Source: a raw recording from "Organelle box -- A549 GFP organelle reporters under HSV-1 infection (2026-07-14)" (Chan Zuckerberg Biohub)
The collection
Live A549 human lung adenocarcinoma cells, each well carrying one GFP-tagged organelle marker, were left uninfected or given mCherry-tagged herpes simplex virus 1 (HSV-1) at MOI 3, to film organelles with and without infection. For this marker there are 32 infected-condition fields (wells C4, D4) and 18 uninfected control fields (A4, B4). Fields of one well may overlap and are not independent replicates.

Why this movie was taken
It is one routine field of the infected condition, not chosen for what it shows. Four panels show the same field. Top left: GFP-tagged MAP1LC3B, a marker for autophagosomes (maximum projection, possibly not the cells' whole depth). Top right: label-free phase, one plane. Bottom left: viral mCherry, which marks infected cells, one plane. Bottom right: Hoechst (DNA), one plane. Spinning-disk confocal, 0.351 µm per pixel. Six frames, at 0, 3, 6, 9, 12 and 15 h after virus addition; cells can move, divide or detach unseen between frames. Fluorescence is shown with gamma 0.7 and fixed contrast; the brightest parts can saturate. Bleaching, drift and focus are uncorrected.

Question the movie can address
Do the MAP1LC3B signal, viral mCherry, cell shape and number, and nuclei change over 15 h after virus addition, and if so, when and in which cells?

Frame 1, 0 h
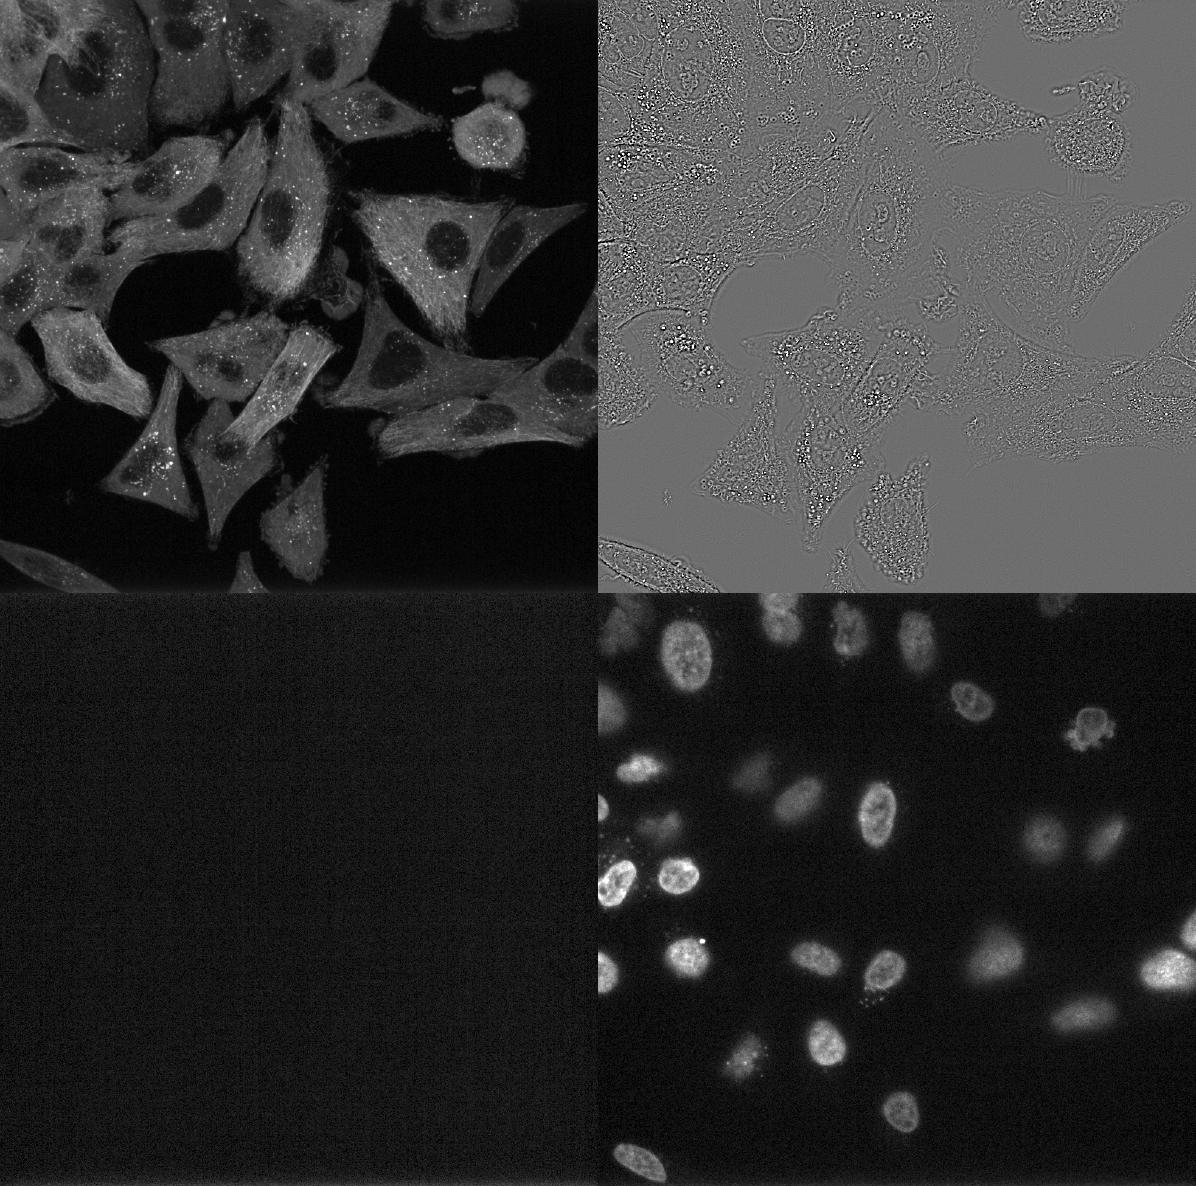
These A549 lung epithelial cells are running ordinary autophagy just as HSV-1 is added. In the tagged cells, LC3B exists in two main pools: a soluble form spread through the cytosol, and a lipidated form anchored to autophagosome membranes, which appears as puncta until lysosomes degrade the cargo. Here most LC3B is diffuse and the nuclei stand out darker. In several cells it has a fibrous texture, probably because LC3 associates with microtubules, as known from other work. Puncta are scattered and uneven: a triangular cell at the lower edge of the group carries a cluster of large ones beside its nucleus, while neighbours have few. Puncta number reflects formation minus clearance, so this does not measure flux, and GFP-LC3 can also aggregate.

No cell shows viral mCherry above background, as expected before viral gene expression; it does not show which cells have taken up virus. Most cells are flat and spread, with oval interphase nuclei and open space between groups. One rounded, blebbing cell near the upper right has irregular DNA, so it was probably already stressed or dying before infection could act.

In other cells, HSV-1 ICP34.5 blocks Beclin 1-dependent autophagy, so puncta could rise from cell defence or fall from viral suppression.

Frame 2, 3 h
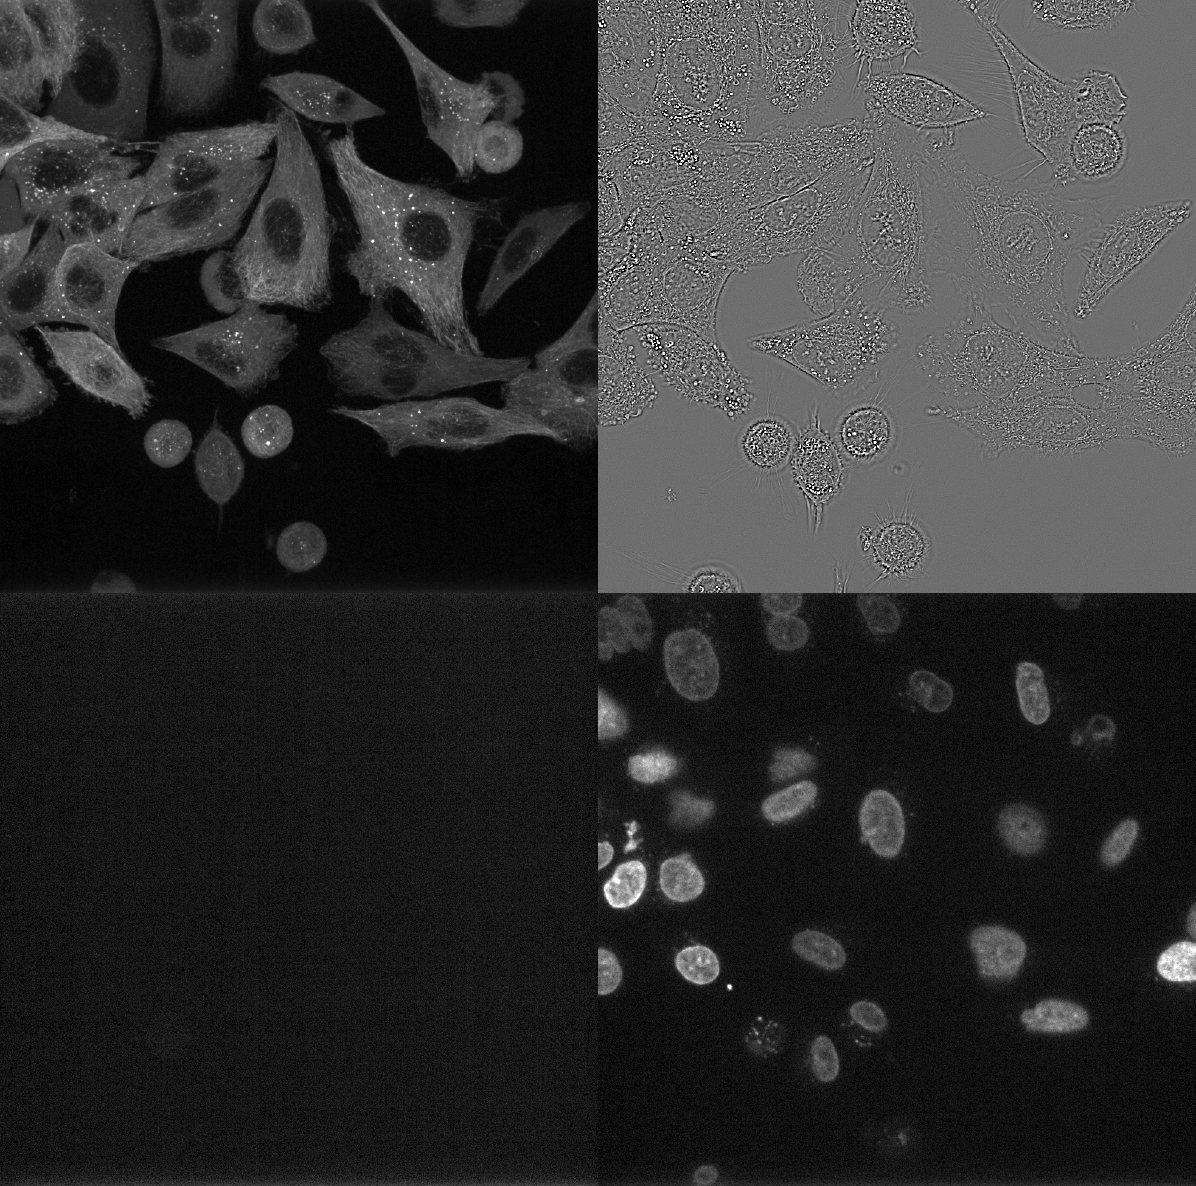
Isolated cells at the lower edge of the group, and one at the top, are pulling in and rounding up, while most cells in the denser group stay flat. The triangular cell and its neighbours are now spheres or a short spindle, tethered by thin retraction fibres, so they have contracted but not fully released their adhesions. Two still show small, smooth nuclei, which argues against mitosis in those two; other rounded cells' DNA is faint, probably because it has lifted out of the single Hoechst plane.

Viral gene expression may be just starting in one of them: the former triangular cell carries a trace of mCherry that matches its outline, near the detection limit, while the other rounded cells carry none. The area covered by cells has dropped about 12%; in four uninfected fields it grew 14–17% over the same interval as cells stayed spread, and a field of a second infected well also contracted. That favours an effect of adding virus over poor attachment or routine handling, though it cannot say which cells are infected.

The rounded cells have lost the fibrous LC3B texture, probably as their cytoskeleton reorganises. LC3B puncta look more distinct in the large spread cell and a few neighbours, without a uniform rise or fall.

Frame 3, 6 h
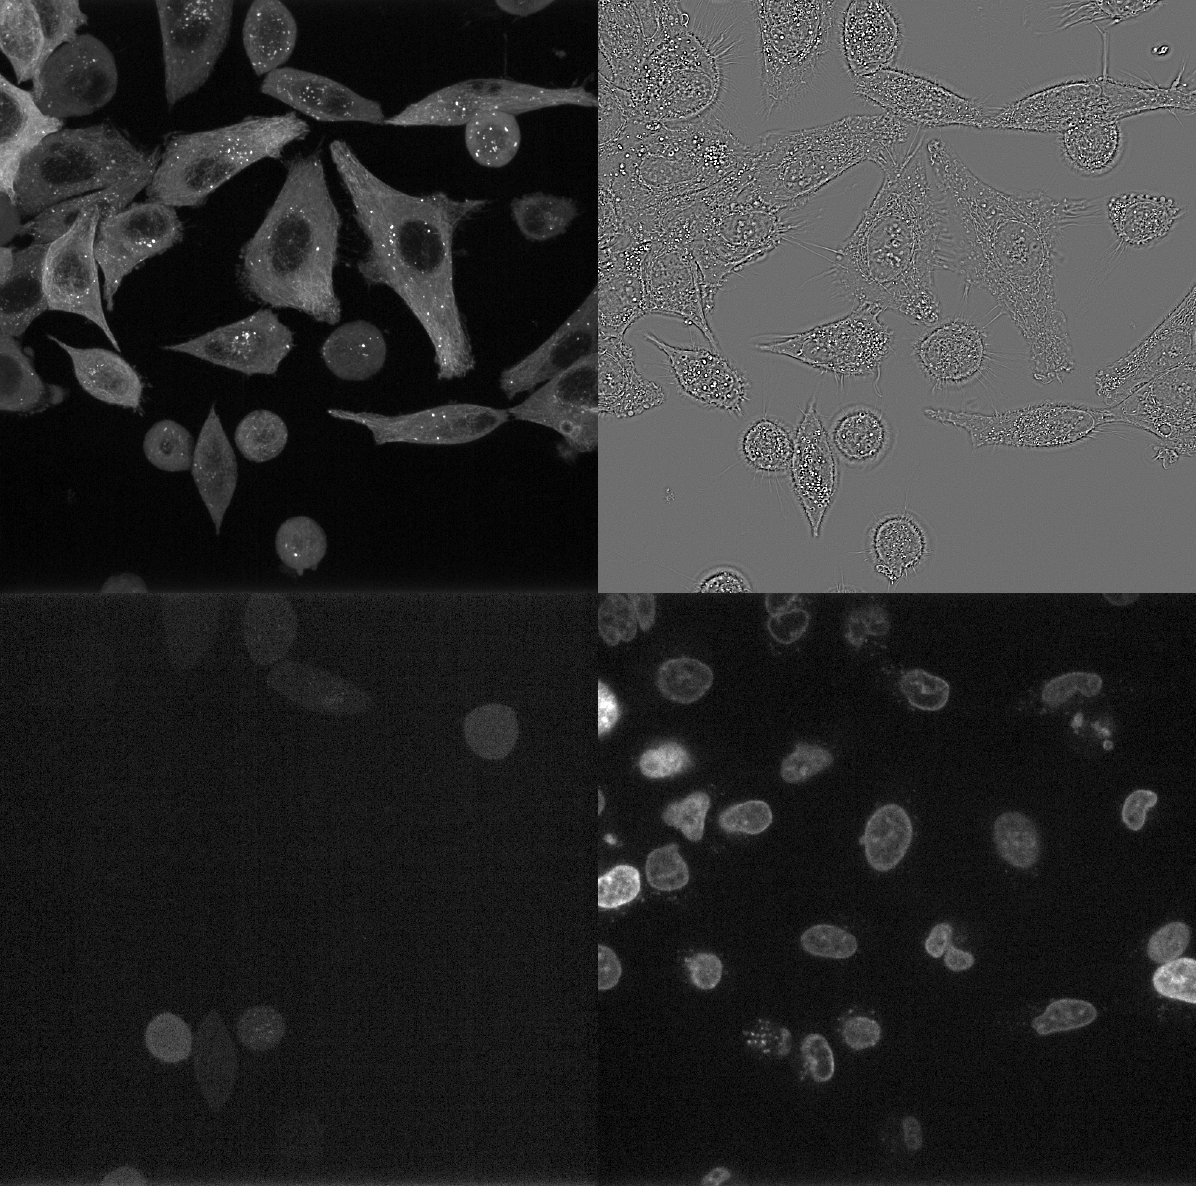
Viral gene expression has become detectable in a subset of cells, mostly contracted ones. mCherry now fills the rounded trio below the group (strongest in the sphere that carried a trace at 3 h, weak in the spindle), a sphere near the upper right, and fainter cells along the top; the lowest sphere is barely above background. A single plane favours thick, rounded cells over flat ones, so the real infected set may be larger. The trio rounded before or just as its reporter appeared, which fits early viral effects on adhesion and cytoskeleton but does not prove them.

Nuclear remodelling has begun in some of these cells: the trio's spindle and mCherry-positive cells along the top show Hoechst at the rim around a darker interior. In other cells, expanding HSV-1 replication compartments push host chromatin outward from about 4 h [PMC6832731], so this is probably genome replication.

Contraction is spreading: large flat cells narrow, gaps open in the group, and a formerly flat cell below the large spread cell has apparently become a sphere with a bilobed nucleus. It lacks clear mCherry, so its rounding precedes detectable expression or has another cause.

LC3B shows no single response. The upper-right sphere has gained bright puncta, but its DNA looks fragmented, so it may be dying; the mCherry-positive spheres of the trio have dimmer or fewer puncta than at 3 h. Viral block, altered clearance and cell stress remain unresolved.

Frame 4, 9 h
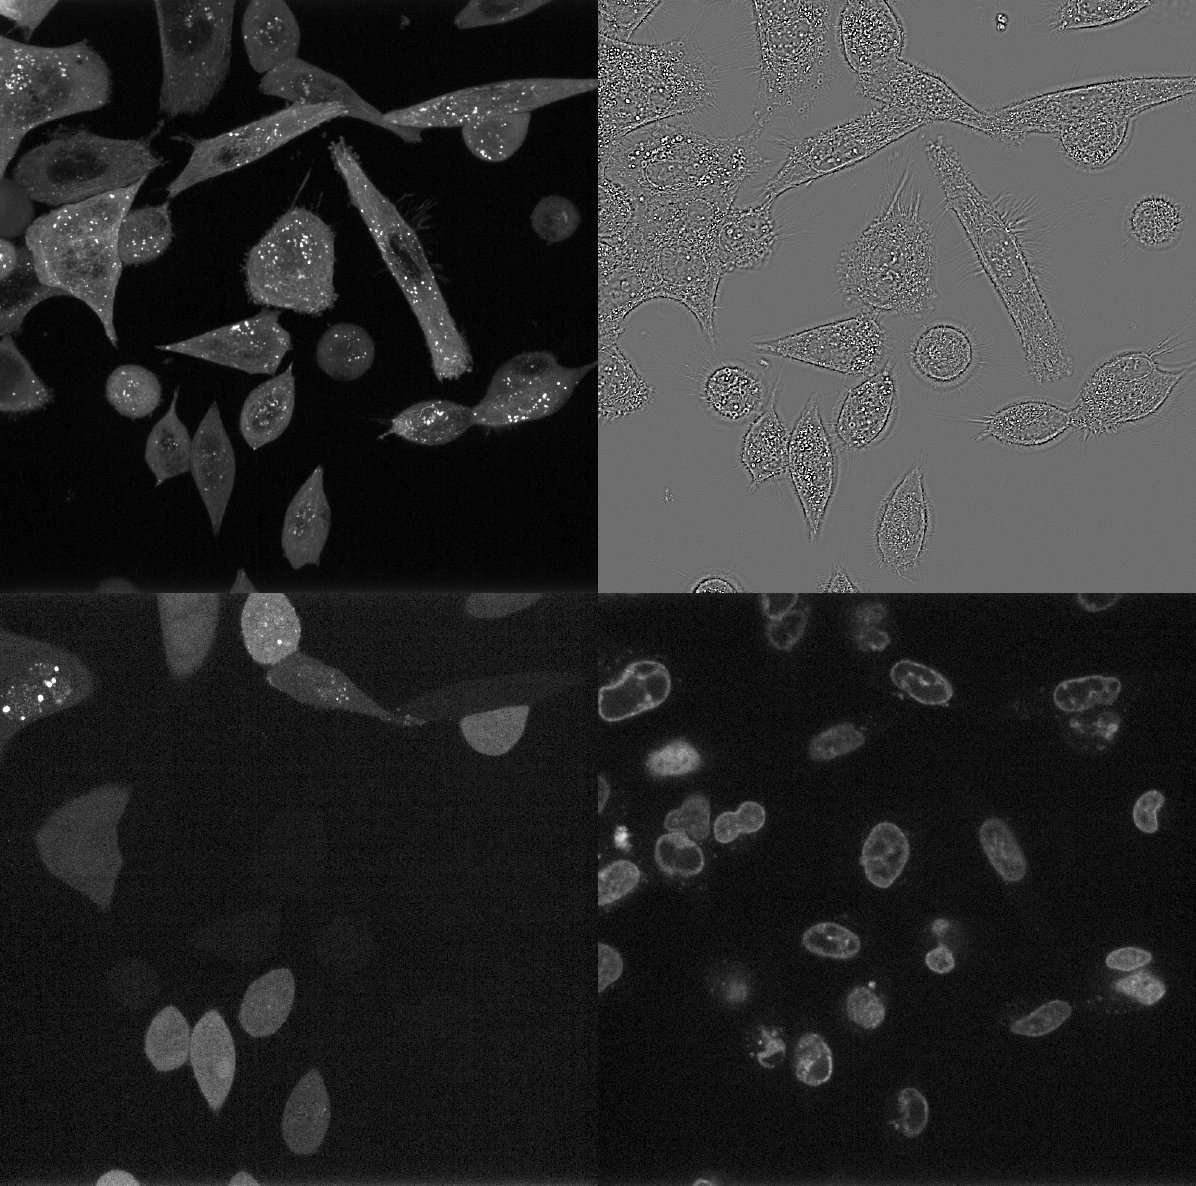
Viral gene expression is now rising and spreading: mCherry brightens in the trio, the lowest cell, the cells along the top and the upper-right sphere, and appears in a polygonal cell of the left group. Rimmed nuclei become more common and more pronounced, including in a large mCherry-positive cell at the upper left, as expected if replication compartments are growing. That cell's bright mCherry puncta could be viral assemblies or lysosomal material. The polygonal outline encloses two nuclei, only one strongly rimmed; at 6 h these appeared to belong to two overlapping cells, so they may have fused, or may still overlap.

LC3B puncta increase in many cells, including the large central cell and its rod-like neighbour, where mCherry is barely or not detectable; across the field, bright puncta nearly double from 6 h. A field-wide viral block looks unlikely, though the trio's spindle keeps few. Increased formation, slower clearance or stress could each explain the rise; contraction may also crowd puncta.

Rounding is partly reversible: the trio's two spheres and the lowest sphere have elongated again as mCherry rose, weakening my reading of rounding as steady viral progression. Other cells still contract: a tapering cell beside the left group has become a sphere with only faint mCherry, and the rod-like cell narrowed, leaving retraction fibres.

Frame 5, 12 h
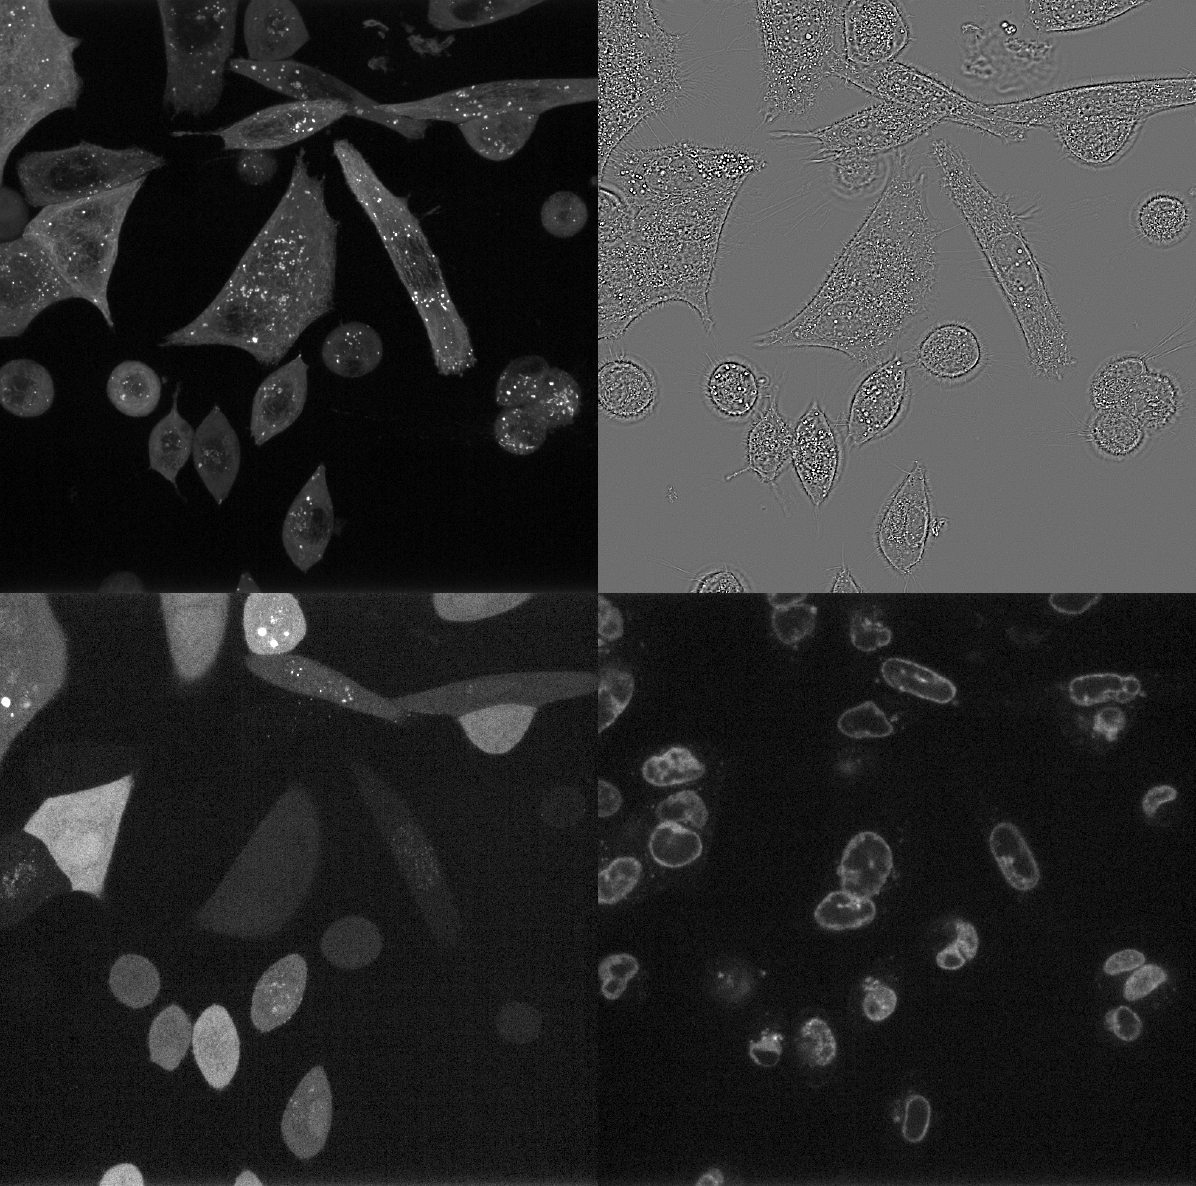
Infection has moved into a later, more productive phase, with viral protein accumulating steeply. The polygonal cell of the left group brightens most, about fivefold since 9 h, and evenly around its two nuclei; mCherry is slightly enriched over both, although only one has its Hoechst fully confined to the rim. mCherry is now also clear in the sphere with the bilobed nucleus, supporting early rounding before detectable expression there, and faint in the large central and rod-like cells. A spindle-shaped cell just above them has a strongly rimmed nucleus but no clear mCherry, so chromatin can be displaced before the reporter shows.

The central cell and its lower neighbour now look like one cell: a single outline encloses two adjacent nuclei, and weak mCherry spans both. Viral glycoproteins can fuse cells, so this is probably fusion, but tight overlap is not excluded. At the right, the linked cells have rounded into a three-lobed cluster, where one lobe has faint mCherry and a rimmed nucleus; all three nuclei were present at 9 h, so this needs no division. A rounded, mCherry-negative cell has left the left group, and a similar, out-of-focus sphere now sits above the central cell, so it has probably detached and drifted.

LC3B puncta fall in the polygonal and upper-left cells as diffuse mCherry rises, yet remain abundant in the weakly expressing central and rod-like cells. Late viral suppression could explain this, as could faster clearance; the lowest spindle, which keeps distinct puncta, argues against a simple rule.

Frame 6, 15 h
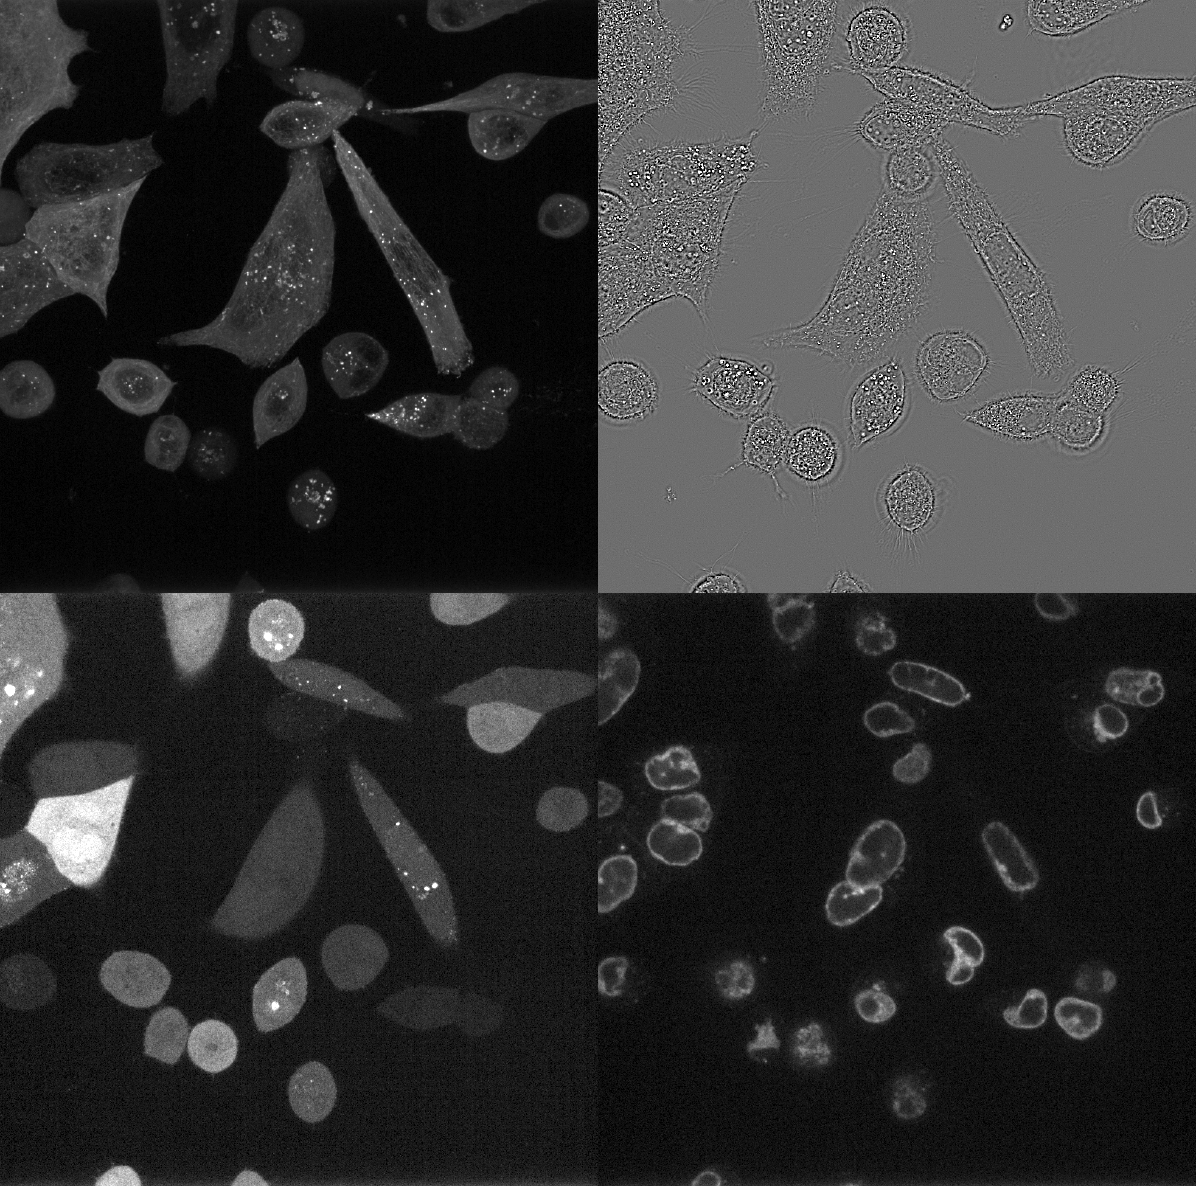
Viral expression has now reached most cells, but they remain asynchronous. mCherry becomes clear in the right-hand sphere and the upper cell of the left group, and faint in more of the right-hand cluster, where two nuclei are now rimmed with dark interiors and the third is out of focus, fitting growing replication compartments. The spindle-shaped cell whose nucleus was rimmed at 12 h only now shows faint mCherry. The polygonal cell brightens further, especially over its nuclei, the second of which is now rimmed too. In the rod-like cell, fine mCherry speckles give way to fewer, larger puncta, perhaps merging viral assemblies or lysosomal material.

LC3B still follows no single rule. Puncta thin in the central cell, by roughly a third to a half, and modestly in the rod-like cell, but the lowest spindle rounds up and gathers coarse LC3B clumps as its diffuse pool dims, fitting recruitment, failed clearance or aggregation. The trio's brightly expressing spindle also becomes a sphere, whereas one cluster lobe re-spreads with many puncta, so shape still changes both ways.

The central cell keeps one outline around two nuclei, consistent with fusion, as does the polygonal cell; sharp mCherry boundaries between the polygonal cell and its neighbours argue against free mixing there. The upper-right sphere, whose DNA looked fragmented at 6 h, persists with bright mCherry and a rimmed nucleus, weakening the idea that it was dying. No widespread cell loss is evident by 15 h.

